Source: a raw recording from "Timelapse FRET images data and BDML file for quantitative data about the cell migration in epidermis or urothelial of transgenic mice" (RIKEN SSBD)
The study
The authors use intravital two-photon imaging to compare cell movement in ear epidermis and bladder urothelium of anaesthetised adult mice expressing the ERK FRET sensor EKAREV. Tissue is unwounded, needle-wounded (skin) or laser-ablated (bladder); some wounded mice receive the MEK inhibitor PD0325901.

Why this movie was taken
It is one of several recordings of needle-wounded ear epidermis with the inhibitor; a no-drug wounded recording is also deposited. The sensor is the cytoplasmic form, EKAREV-NES, so nuclei are dark. Grey is the CFP channel alone, not a ratio: brightness does not report ERK activity. The skin was wounded with a 29-gauge needle about 2 h before imaging. PD0325901 (5 mg/kg) was injected intravenously during imaging, at an unknown frame (protocol implies about 3 h after wounding, unconfirmed). 99 frames, 10 min apart, 0 to 980 min; 0.776 µm/pixel, field about 397 µm wide. Each frame is one optical plane, apparently chosen from a z-stack; focus varies, so layer and brightness can change for optical reasons. Frames are not aligned; whole-field jumps can be animal or stage motion. No structures are labelled.

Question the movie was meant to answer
How, if at all, do epidermal cells move around a needle wound when MEK is inhibited during imaging?

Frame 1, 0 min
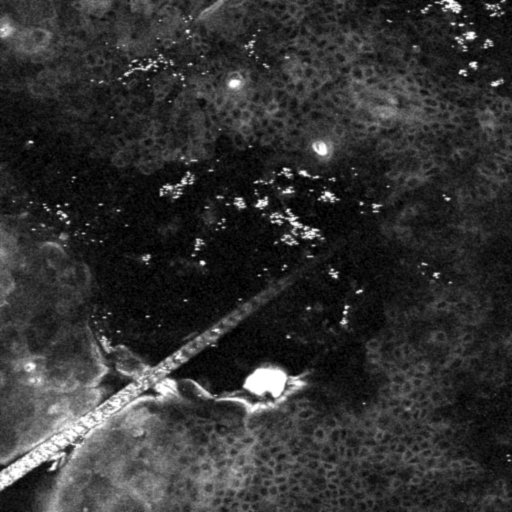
The mouse ear epidermis is a thin, layered barrier: basal keratinocytes divide on the basement membrane, and their daughters rise, flatten and cornify. In wounded epithelia generally, cells at and behind the edge loosen their attachments and migrate as a sheet to re-cover the gap. Growth-factor signalling through Ras, Raf, MEK and ERK, often spreading as waves, promotes that movement. PD0325901 blocks MEK, so the experiment asks how much migration persists without ERK activation.

About 2 h after injury, the epidermis is interrupted by a roughly 200 µm sensor-poor area, probably the needle wound, although part of it may be tissue lying outside this optical plane. On its right and lower sides, small, tightly packed keratinocytes, about 10 µm across with sensor-filled cytoplasm and dark nuclei, form a still cohesive sheet that looks basal or low suprabasal. At lower left the same plane probably cuts the broader, flatter upper layers. A hair shaft, with its ladder-like medulla, crosses the gap. The intensely bright mass on the lower margin is probably dead cells or crust, and the scattered granules are of uncertain origin. One frame shows neither migration nor ERK activity, and whether the drug has been given is unknown.

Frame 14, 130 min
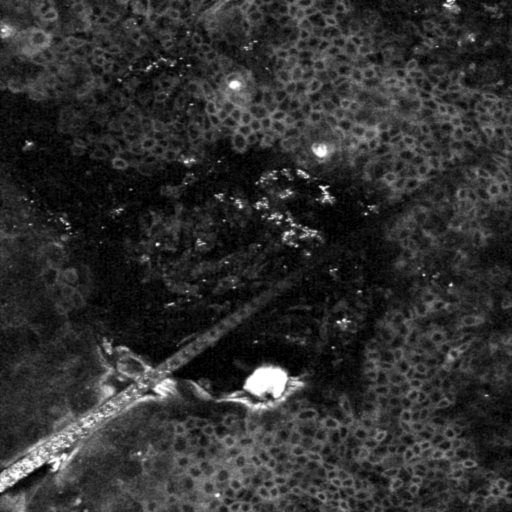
The keratinocyte sheet has not clearly begun to close the gap. Its upper and right margins end almost where they did, relative to the fixed hair and crust, so any net advance is at most about one or two cell widths in 130 min. In other skin wounds, keratinocytes often need hours to loosen their attachments before migrating, so this stillness cannot be credited to MEK inhibition, especially with the injection time unknown.

The clearer change is inside the gap. Faint, irregular and elongated profiles appear on its left by 20 to 40 min and multiply, without an obvious stream from the margin. They could be wound-bed fibroblasts or arriving leukocytes, or tissue brought into view as the optical plane shifts. Such a shift is likely, because small keratinocytes replace the flat upper layers at lower left. For the same reason, the sharper, somewhat larger outlines of many surrounding keratinocytes do not establish swelling or spreading.

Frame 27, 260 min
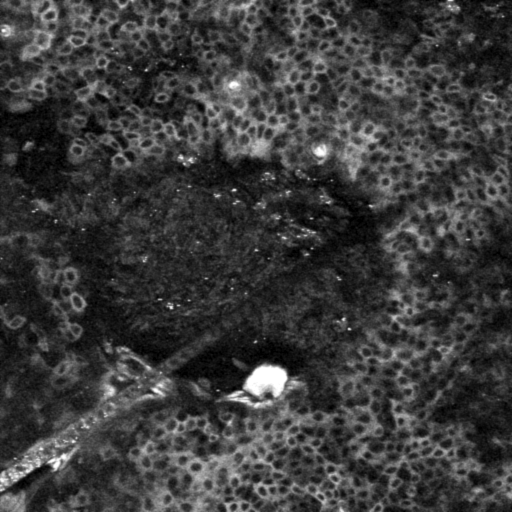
The wound still has not closed, but the keratinocyte sheet has started to move toward it. From roughly 150-180 min, cells on the right, at the rim and tens of micrometres behind it, drift inward together by about 4-8 µm, while those above and below move only about 2-4 µm. Because whole rows move past the fixed follicle, and not only the edge, this is probably early collective crawling. From about 200 min, a tapered, sensor-rich tip projects into the gap on the upper right and keratinocytes on the right rim become curved or elongated, which fits the start of protrusion. Near the crust, the lower-right sheet reaches one or two cells farther in; part of that gain is edge cells newly brought into the plane.

The imaged level has probably moved deeper, or swelling has raised the tissue: the hair and granules fade as keratinocytes sharpen on all sides. Inside the gap, the elongated profiles give way to a continuous, fine, fibrous texture without keratinocyte outlines. That weakens the earlier suggestion of arriving cells and favours dermal matrix or clot, though neither is labelled. Slow closure still cannot be attributed to MEK inhibition.

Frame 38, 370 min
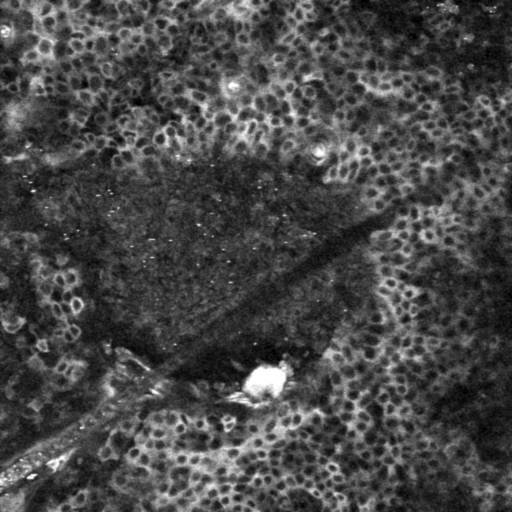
The keratinocyte sheet now streams into the wound from the right, upper right and lower right. Cells within about 60 µm of the right rim travel a median of 11-12 µm toward the gap in 110 min, about 6 µm per hour, and cells farther back still travel about 9 µm, all past a follicle that does not move. Movement carried so far back through rows that keep their neighbours is collective migration, probably driven by protrusion and traction on the matrix. The rim itself gains about 10-20 µm; at the lower right most of that comes by about 300 min. The earlier tapered tip resolves into elongated, side-by-side keratinocytes pointing into the gap beneath the follicle.

Repair is uneven: cells along the upper margin move only about 2 µm, those below the crust about 7 µm, and the left cluster stays in place. Focus changes still add to the edge gain, since blurred rim cells sharpen into rounded outlines, but they do not explain the shared drift behind it. The dark diagonal cleft on the right is probably the hair's shadow, not a tear. If the drug was given on the implied schedule, clear migration proceeds after it, but neither injection time nor ERK activity is shown.

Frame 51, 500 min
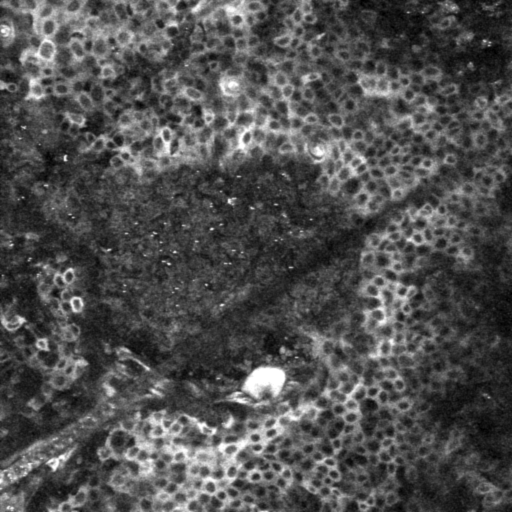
The right-hand keratinocyte sheet keeps moving into the wound but more slowly. Cells near the right rim travel about 7 µm in 130 min, those farther back about 3 µm, with speeds falling from about 5 µm per hour before 420 min to about 2 µm per hour at 420-470 min. Beside the crust a local tongue runs ahead: its leading tip gains up to about 30 µm, most of it by 440 min. Below the follicle, keratinocytes fill another 10-18 µm, and the formerly elongated, parallel cells become rounder and closely packed, as if followers are filling in behind the front.

The tongue remains joined to the sheet, favouring collective crawling, probably through Rac-driven protrusion and integrin traction. Its faint, poorly resolved front cells may be flattened or tilted out of the plane, so the tip distance is less certain than the tracked cells. The upper margin and left cluster still barely move. The diagonal cleft stays put as cells advance on both sides, supporting a hair shadow.

The slowing could reflect MEK inhibition, crowding or loss of matrix grip; without the injection time or ERK activity these cannot be separated. If MEK is already blocked, ERK-independent or residual signalling still sustains movement.

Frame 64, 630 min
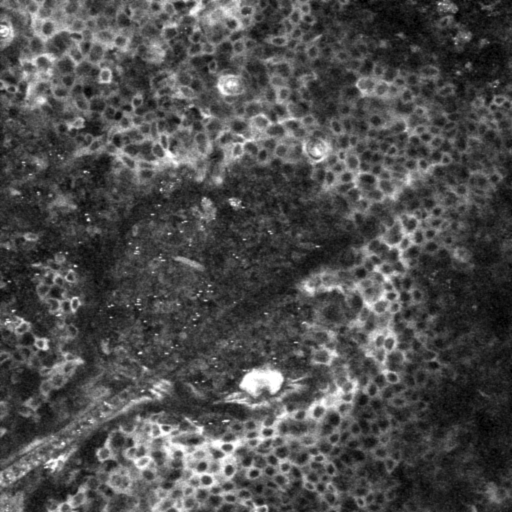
The keratinocyte sheet on the right continues to migrate, and projections appear ahead of its rim. Cells around the right rim travel about 9 µm inward in 130 min and those below the follicle about 11 µm, while the upper margin moves about 3 µm and the left cluster stays put. From about 590 min, and most clearly by 610-630 min, sensor-bearing cells appear up to about 45 µm ahead of the well-resolved rim. They remain joined to the sheet, which fits a few front cells leading collective crawling, but such an abrupt appearance far exceeds the pace of the tracked cells and is probably partly optical.

The earlier tongue beside the crust supports that caution. Its faint front spreads until about 590-610 min, then resolves into a few polygonal cells farther back, so withdrawal cannot be told from leaving the plane. The hair shaft sharpens and the follicle rings widen, suggesting a more superficial level; some projecting cells could be suprabasal.

The upper margin puts out only small lobes, about 10 µm. Granular bodies appearing inside the gap by 540 min stay put, favouring debris over crawling leukocytes. Any MEK-dependence remains untested here.

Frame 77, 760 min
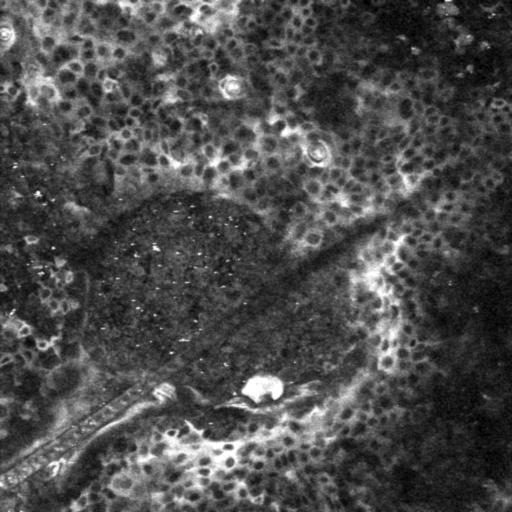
Keratinocyte migration speeds up again around most of the wound. In 130 min cells below the follicle travel about 20 µm, those near the right rim about 14 µm, and those below the crust about 10 µm. The upper margin, nearly still until now, joins in with about 9 µm. Cells slide past the stationary follicle, so the interfollicular sheet itself is flowing. Just above the hair shadow the visible edge gains more, roughly 30-50 µm, much of it between 670 and 700 min; that excess over the tracked cells is probably thin or out-of-plane front cells coming into view. One rounded cell behind the hazy patch there moves about 10-12 µm inward from 700 to 760 min, in keeping with the fast crawl around it.

The right-hand projections do not persist: their cells blur from 670 min and are largely gone by 760 min, leaving the sharply resolved rim. Cells behind them are still moving inward, so loss from the plane is more likely than retraction of the sheet, and a fingered advance is not secure.

The upper edge gains a hazy border, probably thin or tilted cells, giving the gap a smooth, rounded outline there. The left cluster stays put. Dependence on MEK is untested here.

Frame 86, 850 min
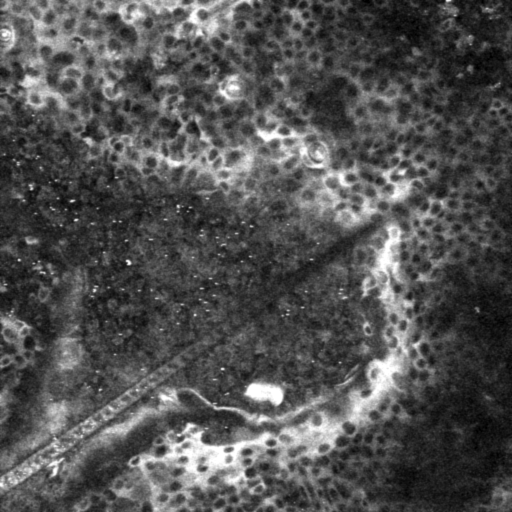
Keratinocytes keep streaming toward the wound even though the edge visible in this plane recedes. In 90 min tracked cells move inward by about 6 µm on the right, 8 µm below the follicle and 5 µm along the upper and lower margins. Meanwhile the right rim narrows and its inner border falls back roughly 5-20 µm relative to the unmoved follicle, mainly by 820 min. The upper hazy border fades, part of the left cluster disappears, and the hair becomes resolvable farther across the gap. Cells moving in while their border moves out argues against active retraction and favours a more superficial plane, beneath which the advancing front may be hidden. The larger, more widely spaced cells with round nuclei along the lower margin could then be suprabasal, which may cover less of the wound than the basal cells beneath.

Below the follicle, the rounded cell followed earlier appears to move another 5-10 µm inward by 790 min, then becomes indistinct. Its hazy leading patch also thins, so the earlier 30-50 µm edge gain now looks partly layer-dependent. One small ring-shaped cell left inside the right rim at 850 min could be a keratinocyte or a leukocyte. Migration has not arrested, whether or not MEK is blocked.

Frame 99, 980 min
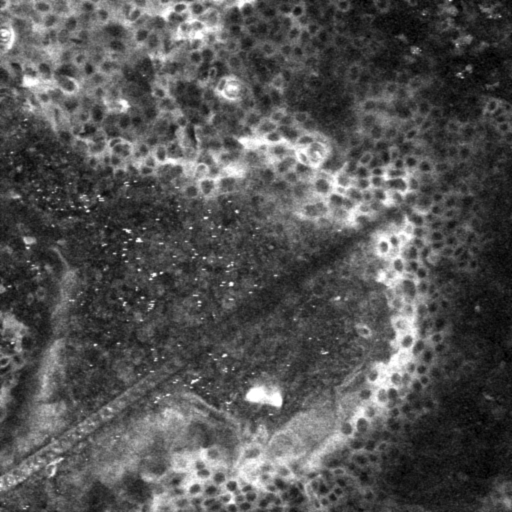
Keratinocytes are still moving toward the wound at the end, about 18 h after needling, although the gap stays open in the imaged layer. In the last 130 min cells on the right and below the follicle travel about 8-9 µm inward and the upper margin about 7 µm, roughly 3-5 µm per hour; the lower side slows to about 2 µm in all. The visible rim does not follow: the middle of its right side lies about 5 µm farther out. The sheet is therefore flowing into a border that does not advance in this plane, so cells probably pile up there or pass out of view, and the true basal front cannot be located. Near the hair shadow, a rounded rim cell that sharpens by about 880 min moves about 5 µm inward by 980 min. A small knob of cells on the lower side sharpens by 890 min but stays in place, then blurs under haze.

That haze is smooth and lacks nuclei, with straight, fold-like borders; it spreads from 890 min beside the crust and later over the lower margin. It is probably cornified sheet or crust, cut obliquely as the plane shifts. The hair fades again, so tilt or uneven swelling also contributes.

The isolated ring-shaped cell moves no more than about 3 µm in 130 min, arguing against a crawling leukocyte but fitting a detached keratinocyte. Migration here persists to the end; linking incomplete closure to MEK inhibition requires the injection time, ERK ratios and untreated wounds.

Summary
Mouse epidermis renews from basal keratinocytes and, when broken, generally re-covers the gap by sheet migration, which MEK-ERK signalling promotes. About 2 h after needling (0 min), cohesive keratinocytes surrounded a sensor-poor area roughly 200 µm across. They stayed nearly still to 130 min, then the right side began to drift inward from roughly 150-180 min. Between 260 and 370 min the sheet on the right, upper right and lower right streamed toward the wound at about 6 µm per hour, with cells far behind the rim moving too, so this was collective migration rather than edge movement alone. It slowed to about 2 µm per hour around 420-470 min, sped up to about 6-9 µm per hour at 630-760 min, when the upper margin joined in, and continued at roughly 3-5 µm per hour on the right and upper sides to the end. Many cells on the upper right travelled about 50-60 µm between 260 and 980 min. The left cluster did not migrate.

The visible edge tells a different story. Projections at 590-630 min did not persist, a 30-50 µm edge gain below the follicle by 760 min was partly layer-dependent, and from 760 to 980 min the resolved rim shifted outward as the plane changed and anucleate sheets, probably cornified, appeared. The gap was still open in the imaged layer about 18 h after needling, but the basal front may have been out of view.

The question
The movie answers this partly. Keratinocytes move as a connected sheet, unevenly, mostly from the right and upper right and later from above, over distances of tens of micrometres. The 260-370 min and 630-760 min frames show it best, and 850-980 min shows it has not stopped. If the drug was given about 3 h after wounding, nearly all this movement occurred under treatment, so MEK inhibition did not abolish migration.

The one untreated wound recorded in the dataset, of similar size, filled with keratinocytes by about 700 min, with cells converging from all sides at similar speeds, up to about 8 µm per hour on its fastest side. Here the gap stayed open longer and one side did not contribute, but tracked cells were not clearly slower. In two other inhibitor recordings, cells moved more slowly, mostly below 2-3 µm per hour and fading, and the wounds stayed open to their ends at 480 and about 710 min. Together these fit a delay in closure under the drug. They do not prove it: there is one untreated wound, injection time and ERK activity are unknown, wound shapes differ, and shifting single planes confound edge position.

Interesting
1. Keratinocytes below the follicle moved fastest, about 20 µm in 130 min by 760 min, while the follicle stayed put and cells from the sheet beyond it slid past. This favours interfollicular cells bypassing a fixed follicle over a follicle-derived contribution; in back-skin scratch wounds basal cells bypass follicles and upper follicle cells do not migrate out [PMC7723264]. Moderate confidence for the flow, low for the origin. Lineage-trace follicle cells and track them in full z-stacks.

2. By 760-980 min, sensor-bright keratinocytes form a narrow, curved band along the right rim, and cells keep flowing into it although its inner border does not advance. This could be a thickened wound lip where cells pile up, or the place where the sheet dips out of the plane. I am confident of the band and the inflow, but not of the cause. Reconstruct the rim in 3D with membrane and basement-membrane markers, with and without inhibitor.

3. A lone ring-shaped cell remains inside the right rim from 850 to 980 min, barely moving. It could be a keratinocyte that detached or was left behind, or the top of a cell still attached below. Low to moderate confidence. Check its connections in z-stacks, and stain for keratin, E-cadherin, CD45 and a death marker.

